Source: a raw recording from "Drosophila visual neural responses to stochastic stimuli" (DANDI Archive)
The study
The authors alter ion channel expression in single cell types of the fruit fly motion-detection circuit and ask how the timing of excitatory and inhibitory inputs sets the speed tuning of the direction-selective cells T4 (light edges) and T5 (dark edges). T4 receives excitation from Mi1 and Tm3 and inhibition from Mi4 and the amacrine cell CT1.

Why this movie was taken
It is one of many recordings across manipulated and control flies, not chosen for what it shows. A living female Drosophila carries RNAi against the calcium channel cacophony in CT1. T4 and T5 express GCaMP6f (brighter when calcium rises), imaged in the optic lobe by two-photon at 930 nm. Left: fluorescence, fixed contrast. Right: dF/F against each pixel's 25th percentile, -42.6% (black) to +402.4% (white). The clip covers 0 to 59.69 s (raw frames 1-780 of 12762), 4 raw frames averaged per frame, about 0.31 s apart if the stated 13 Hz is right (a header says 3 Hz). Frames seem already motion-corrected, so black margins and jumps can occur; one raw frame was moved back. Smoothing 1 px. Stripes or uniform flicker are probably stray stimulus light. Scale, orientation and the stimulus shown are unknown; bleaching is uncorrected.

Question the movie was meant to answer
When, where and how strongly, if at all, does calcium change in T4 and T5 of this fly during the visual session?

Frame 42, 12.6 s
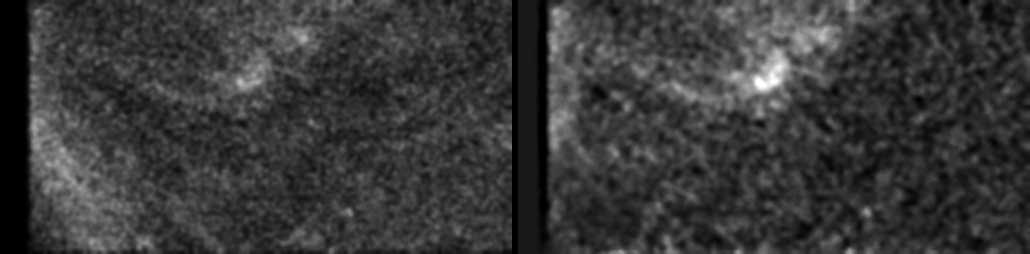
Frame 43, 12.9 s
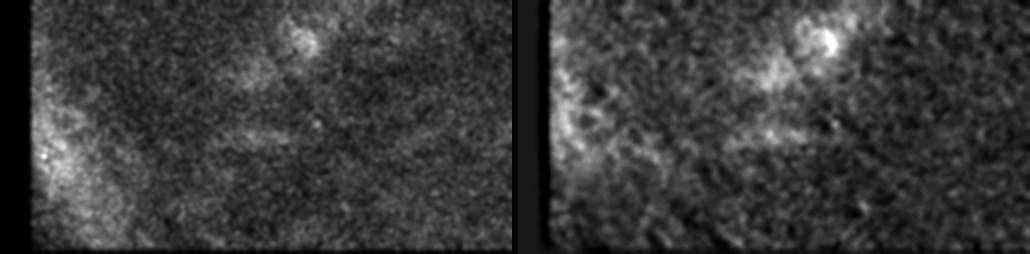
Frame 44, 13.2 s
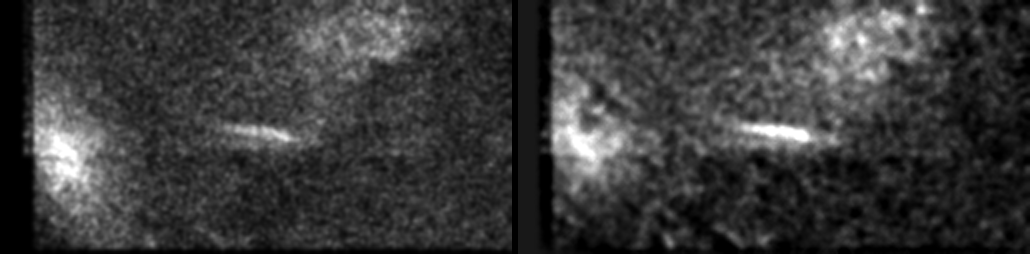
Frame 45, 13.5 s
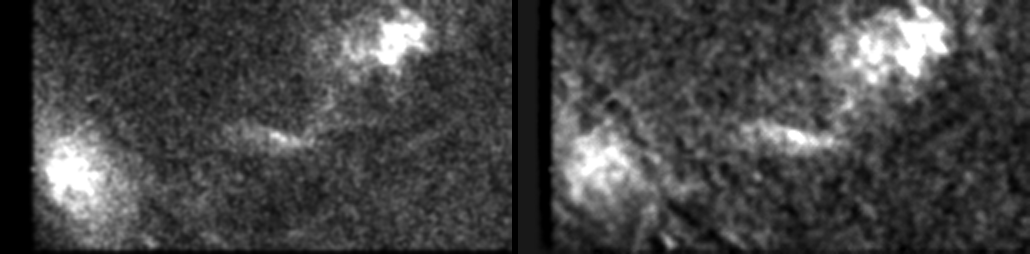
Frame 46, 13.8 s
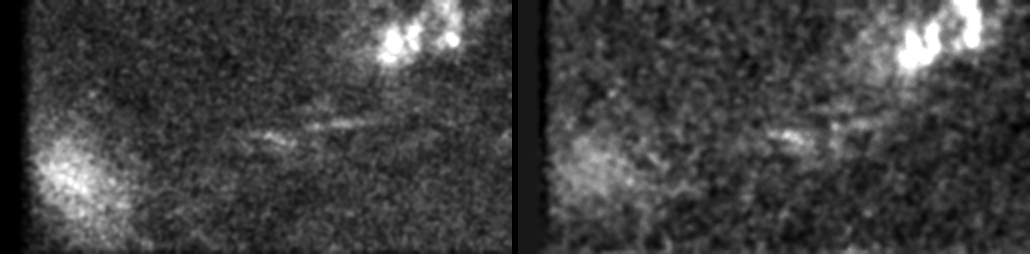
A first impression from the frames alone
Light edges travelling in opposite directions light two parallel, offset bands, possibly different lobula plate layers. Seen: in the first response the clumps lie in a band a short distance inside the field border (12.6-14.2 s). In the third, reversed response the clumps at comparable positions along the border sit right at it (33.5-35.1 s). The mid-field thin process and the dense patch stay at about the same depth from that border, and the first-response clumps are still inside the border at 14.2-14.5 s, after registration has recovered. The inward oblique strand, by contrast, lies in almost the same place at 12.3 and 34.2 s. Known: T4/T5 subtypes with different preferred directions share their dendritic layers but end in separate lobula plate layers. Inference: the strand may be a shared dendritic layer and the two bands may be opposing terminal layers. The notes treat the reversal only as retinotopic order and do not mention this offset.

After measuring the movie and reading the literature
Opposite edge directions light two offset motion bands
When a bright edge apparently crosses the screen one way and later the other way, two parallel, partly overlapping strips of the fly's motion-detecting nerve endings light up, as expected from the known stacking of direction layers.

Two tests the layer reading needs cannot be run: no stimulus record identifies the edges, and no marker identifies the layers. A third, that a dark edge moving the same way should share the light edge's band, is only partly passed. With that said, the reader's observation is real and its interpretation is the likely one.

In the main fly a response at frames 39-49 sweeps rightward along the upper field and one at frames 109-117 sweeps leftward. After alignment on resting landmarks, with vertical corrections of at most 3 px, the bands differ in depth by a median of 34 px. The shift is not made by projection: 7 of 7 matched single frames show it. The oblique strand stays within 5 px over x=130-205. The mid-field process is a poorer landmark than the reader thought.

The bands are offset rather than exclusive. The second band's core also responds in the first sweep (46.9 grey levels against a quiet maximum of 22.8), while the first band's core is silent in the second.

The offset occurs in 5 of 5 testable flies, three with the knockdown and two controls. It is firm in four. In rec_15983202 it vanishes at the strictest threshold, and its light maps correlate at +0.38. A sixth movie could not be tested. Sweep order reverses in all five, and background fluorescence follows the same rise and fall in all six, which suggests a light and a dark edge one way, then both the other way. That is inference.

Dark responses are mixed. E2 lies within about 5 px of E1 in the three knockdown flies but about 13-15 px off in the controls; E4 matches E3 in two of five and clearly fails in rec_15982970, on few pixels. Direction therefore explains the bands better than polarity does, but not cleanly.

A focus change during the first response is unlikely but not excluded: image sharpness rises and landmark correlation dips in frames 44-45. It would have to recur with the stimulus in five flies.

The best explanation is that T4 terminals with opposite preferred directions occupy different lobula plate layers, plausibly 1 and 2. Overlap may come from layer thickness, scattered light or weak null-direction responses; none was tested. The clip holds one sweep per direction, so repeatability within a fly is open.

The source paper could not be read beyond its abstract. Direction-specific sublayers of T4/T5 terminals are already in print (PMC5047565), as is the layer list (PMC5582866). This is an ordinary, useful confirmation of a known map.

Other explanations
1. Misregistration, about 2%. For: frames 42-46 are displaced. Against: mainly sideways, vertical at most 3 px; a second landmark window close to the band is also within 3 px vertically during E3.

2. Focus shift between events, about 4%. For: single plane; landmark correlation falls to 0.38 and 0.31 in frame 44, and sharpness in E1 reaches 6.05 against a quiet 95th percentile of 5.42, so something changed in the plane or brightness. Against: E3 sharpness (4.98-5.30) is at the quiet level, and E1 precedes E3 with the same kind of offset in five flies.

3. Retinotopy or a different edge path, about 3%. For: stimulus not stored. Against: offset at matched positions along the band.

4. Polarity or cell compartment rather than direction, about 3%. For: the dark-edge test is only partly passed. Against: E1 and E3 both accompany a background rise.

5. CT1 cacophony knockdown effect, under 1%. Against: both controls show an offset.

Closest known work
Nearest: PMC5047565 (opened). Two-photon GCaMP5 imaging of T4/T5 terminals; four cardinal directions activate specific lobula plate sublayers. Same phenomenon; differs in gratings rather than edges and no CT1 manipulation. Left as new: only that the known arrangement is visible in these CT1-knockdown flies.

PMC5582866 (opened): states, citing Maisak et al. 2013, layer 1 front-to-back, 2 back-to-front, 3 up, 4 down. Same rule; its own subject is enhancement and suppression.

PMC5737883 (opened): refers to four directional layers; images layer-3 cells only.

PMC6361130, PMC5997761 (abstracts only): state the subtype-to-layer rule.

Maisak et al. 2013: not found in the search, not opened.

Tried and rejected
Projection and frame averaging as the source: the offset appears in single displayed frames (4 raw frames averaged, about 0.3 s), 7 of 7 matched frames in main. Averaging can blur a moving front along the band but not shift it in depth; the raw frames themselves were not available. Excerpting: the clip holds 780 of 12762 frames, so one sweep per direction; repeatability within a fly is untested.

Measurements against: in rec_15982970 the first three of 9 matched frames run the other way or are near zero (-11, -49, -1) and rec_15982268 has one of 7 near zero (3). Negative bins: main -20; rec_15982970 -1; rec_15982268 -11, -5; rec_15983202 -6. Whole-field E1-E3 correlations are positive in all five (0.33, 0.19, 0.03, 0.23, 0.40), and in main 77% of E3 pixels above threshold are also in E1; that measure includes the shared patch and strand and leaves out the top 15 rows, where the E3 band lies.

My first report gave the minimum landmark correlation as 0.38; the second window reached 0.31.

